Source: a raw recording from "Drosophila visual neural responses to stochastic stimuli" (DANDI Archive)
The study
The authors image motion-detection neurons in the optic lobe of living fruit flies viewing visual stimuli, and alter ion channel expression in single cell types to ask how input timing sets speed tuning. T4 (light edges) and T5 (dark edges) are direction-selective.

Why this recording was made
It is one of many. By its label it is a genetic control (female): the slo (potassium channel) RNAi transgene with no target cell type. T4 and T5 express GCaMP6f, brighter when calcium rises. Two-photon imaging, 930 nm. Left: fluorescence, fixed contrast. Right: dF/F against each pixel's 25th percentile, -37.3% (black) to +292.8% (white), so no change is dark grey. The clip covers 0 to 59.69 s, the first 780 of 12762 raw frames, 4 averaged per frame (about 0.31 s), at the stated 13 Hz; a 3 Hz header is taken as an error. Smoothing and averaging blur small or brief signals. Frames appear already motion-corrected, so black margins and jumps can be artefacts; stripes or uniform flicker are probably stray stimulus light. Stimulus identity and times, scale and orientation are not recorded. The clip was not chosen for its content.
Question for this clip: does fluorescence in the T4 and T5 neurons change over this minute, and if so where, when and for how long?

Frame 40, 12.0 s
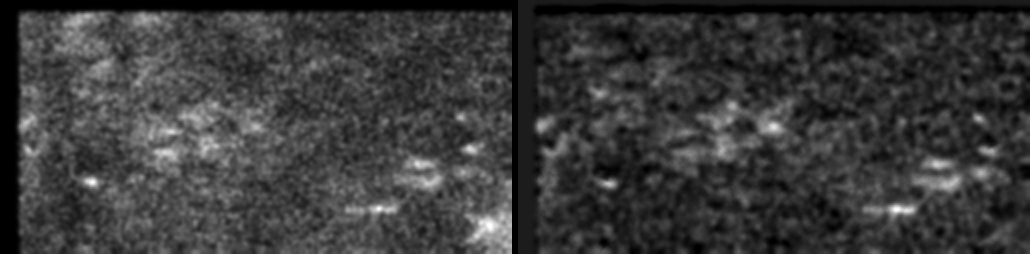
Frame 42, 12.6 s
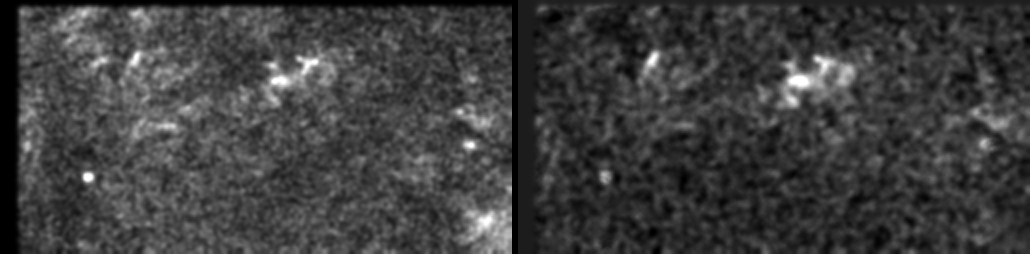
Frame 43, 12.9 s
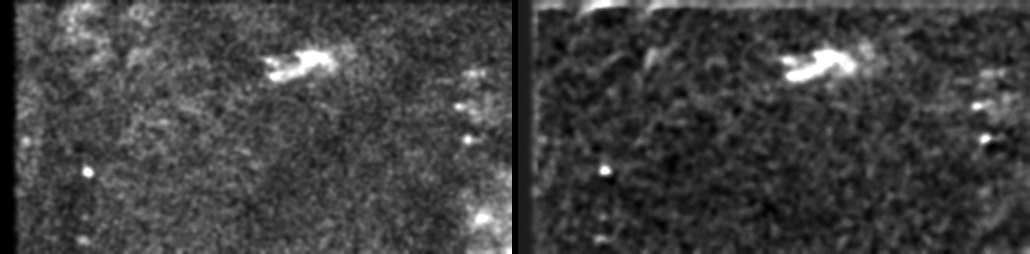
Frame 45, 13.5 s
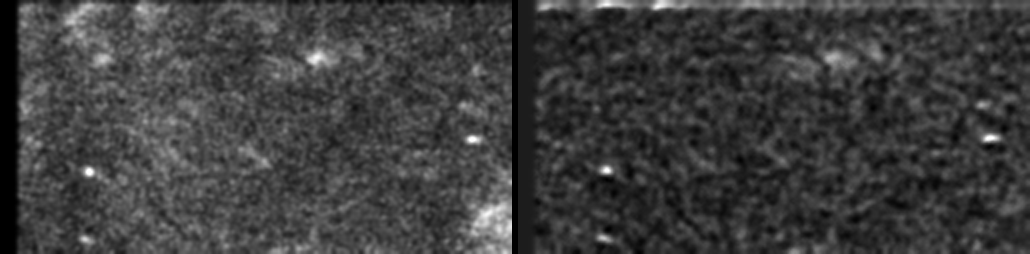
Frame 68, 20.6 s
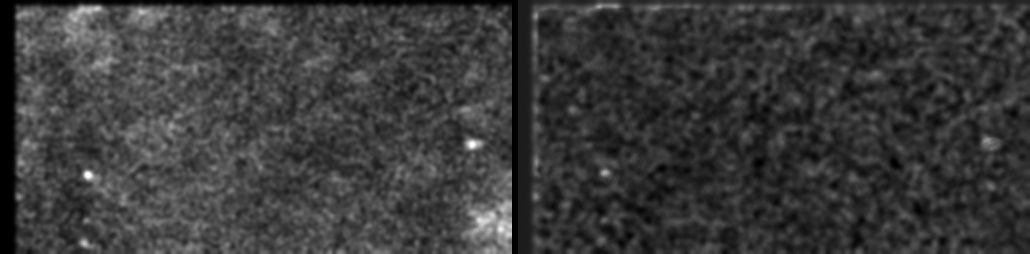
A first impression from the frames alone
The apparently separate groups may be one tilted activity front crossing the whole field. The notes treat these as two or three groups, with some streaks suspected of focus drift. In single frames they lie roughly along one line with the same tilt. At 11.7 s the line joins the margin streak, the patch beyond the isolated varicosity and the group near the lower edge. At 12.6 s it joins the upper-edge streak, the saturated cluster and the faint signal beside the paired spots. At 34.2 s it joins the margin streak, a focus nearer the upper edge, the two saturated foci and a small focus toward the paired spots. The tilt is similar for both travel directions. From established retinotopy, a straight edge over a smoothly mapped array should give a straight front with gaps where columns are unlabelled, out of plane or untuned. If so, the uncertain streaks are real responses.

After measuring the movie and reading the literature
Sweeps of activity only partly share one front
As something, probably a moving edge, crossed the fly's view, two separate strips of motion-detecting cells lit up nearly in step, but small streaks at the left lined up with them in only a few frames and one did not reverse its order when the sweep reversed.

What failed comes first. The reader's test needs many sweeps; this clip has two full ones plus an onset. The three quoted frames do look aligned, but across seven frames the left streaks lie within 10 px of the main-to-right line in 3 of 12 positions (centroids). A single plane fits sweep 1 well (R2 0.95), yet displacing one strip by three frames fits about as well, so that statistic cannot prove one front. Each strip's own tilt is about 8 deg, while the line joining them is 12-21 deg in 5 of 5 frames, and the block interval for the offset between strips spans -0.50 to 0.27 s.

What survives is narrower. Sweeps near 11-13 s occur in 6 of 6 flies, and clear ones near 33-35 s in 5 of 6; travel roughly reverses in those 5. In this fly, main and right strips advance together, the main strip alone predicting the right to 0.11 s, and they recur together in frame 195. Parallel retinotopic strips of direction-selective cells should do this. Outside the top cluster the two sweeps use mostly different pixels (117 shared of 1488 and 1722), which fits subtypes with different preferred directions (established). The stimulus, layers and neuropil are inferred, not seen.

The streaks are real sweep-linked responses: equal image shifts outside the sweeps do not produce them. They fit the main plane in sweep 1 but not in sweep 2, where the upper-left one is 0.50 s late and the margin one 0.36 s early, with block intervals that include zero. The clearer result is order: the upper-left streak brightens lower part first in 2 of 2 sweeps, all intervals above zero, with or without registration, while a main-strip control reverses. Two other controls were too weak. The streak may be another compartment, or simply two unrelated cells. In other flies 1 of 15 left-side groups lay within 0.15 s of the plane, but some reference planes were poor.

Processing could contribute. Four-frame averaging and calcium decay can make events up to 0.3 s apart look simultaneous, so single-frame alignment is partly expected. Motion correction did not create the streak order. The one-minute excerpt leaves two sweeps.

Retinotopy and layer tuning of T4/T5 are known (nearest opened: PMC8769539). The source paper could not be read. This is an ordinary retinotopic sweep, with one small unexplained streak.

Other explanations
1. Left streaks belong to another compartment or depth with its own map. For: UL order does not reverse (2 of 2 sweeps); fibre-like arcs at the left of the median image. Against: sweep-1 timing fits the main plane. About 55%.
2. UL is two patches of different cells or subtypes with unrelated receptive fields, so its 'order' is not a map. Consistent with everything; untested. About 35%.
3. Streaks are motion or focus artefact. For: shifts of about 2 px in the sweeps. Against: equal shifts outside sweeps give none; order is the same unregistered. Focus itself cannot be tested. About 8%.
4. Main-right alignment is inevitable (two groups define a line) or coincidental. For: R2 is insensitive to displacement, tilts disagree, offset interval is wide. Against: main-only prediction within 0.11 s, recurrence in frame 195. About 45% that it is not one exact straight front.
5. Internally generated wave. Against: shared clock times. Under 4%.
6. Full-field flash. Against: delays graded over up to 2 s and reversed travel. Under 2%.

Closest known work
Nearest: PMC8769539 (opened, passages read). Same: GCaMP6f in T4/T5 axon terminals, moving ON and OFF edges, layer-specific tuning, retinotopic receptive-field centres. Differs: the passages read give tuning and receptive-field maps per terminal, not delay planes across strips. Left as new: only the measured alignment in this clip and the non-reversing streak.
PMC5047565 (opened, passages read): layer-specific topographic maps in T4/T5 terminals; gratings and peak maps, not edge timing.
PMC7069908 (opened, review, passages read): four T4/T5 subtypes, one direction per lobula plate layer.
PMC6797552 (opened, passages read): second chiasm inverts the anteroposterior axis from medulla to lobula but not medulla to lobula plate; anatomy only.
PMC13211874 (opened, passages read): T4/T5 terminal responses and direction selectivity; no front analysis in those passages.
PMC12488493 (abstract only, a check, not opened): eye structure and T4/T5 preferred directions.

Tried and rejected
Joint-plane R2 as proof of a common front: rejected after the displacement test. Motion as cause of the streaks: rejected (and unregistered data). Controls for the UL order test: control A (main strip) reverses, +0.86 s then -0.42 s; its sweep-1 interval touches zero registered [-0.04, 0.96] but not unregistered [0.61, 0.93]. Controls B and C were too weak in one sweep each to use (z under 2), so 1 of 3 controls is informative. Margin within-streak fits (R2 0.61, 0.17): uninformative. 48 s repeat elsewhere: frame 195 best matched frame 39 only in other4 (r 0.51), so no common repeat is claimed. Sweep-speed difference (51 vs 75 px/s): not pursued.
Not possible: fitting many repeated sweeps, raw 13 Hz frames, the stimulus log.

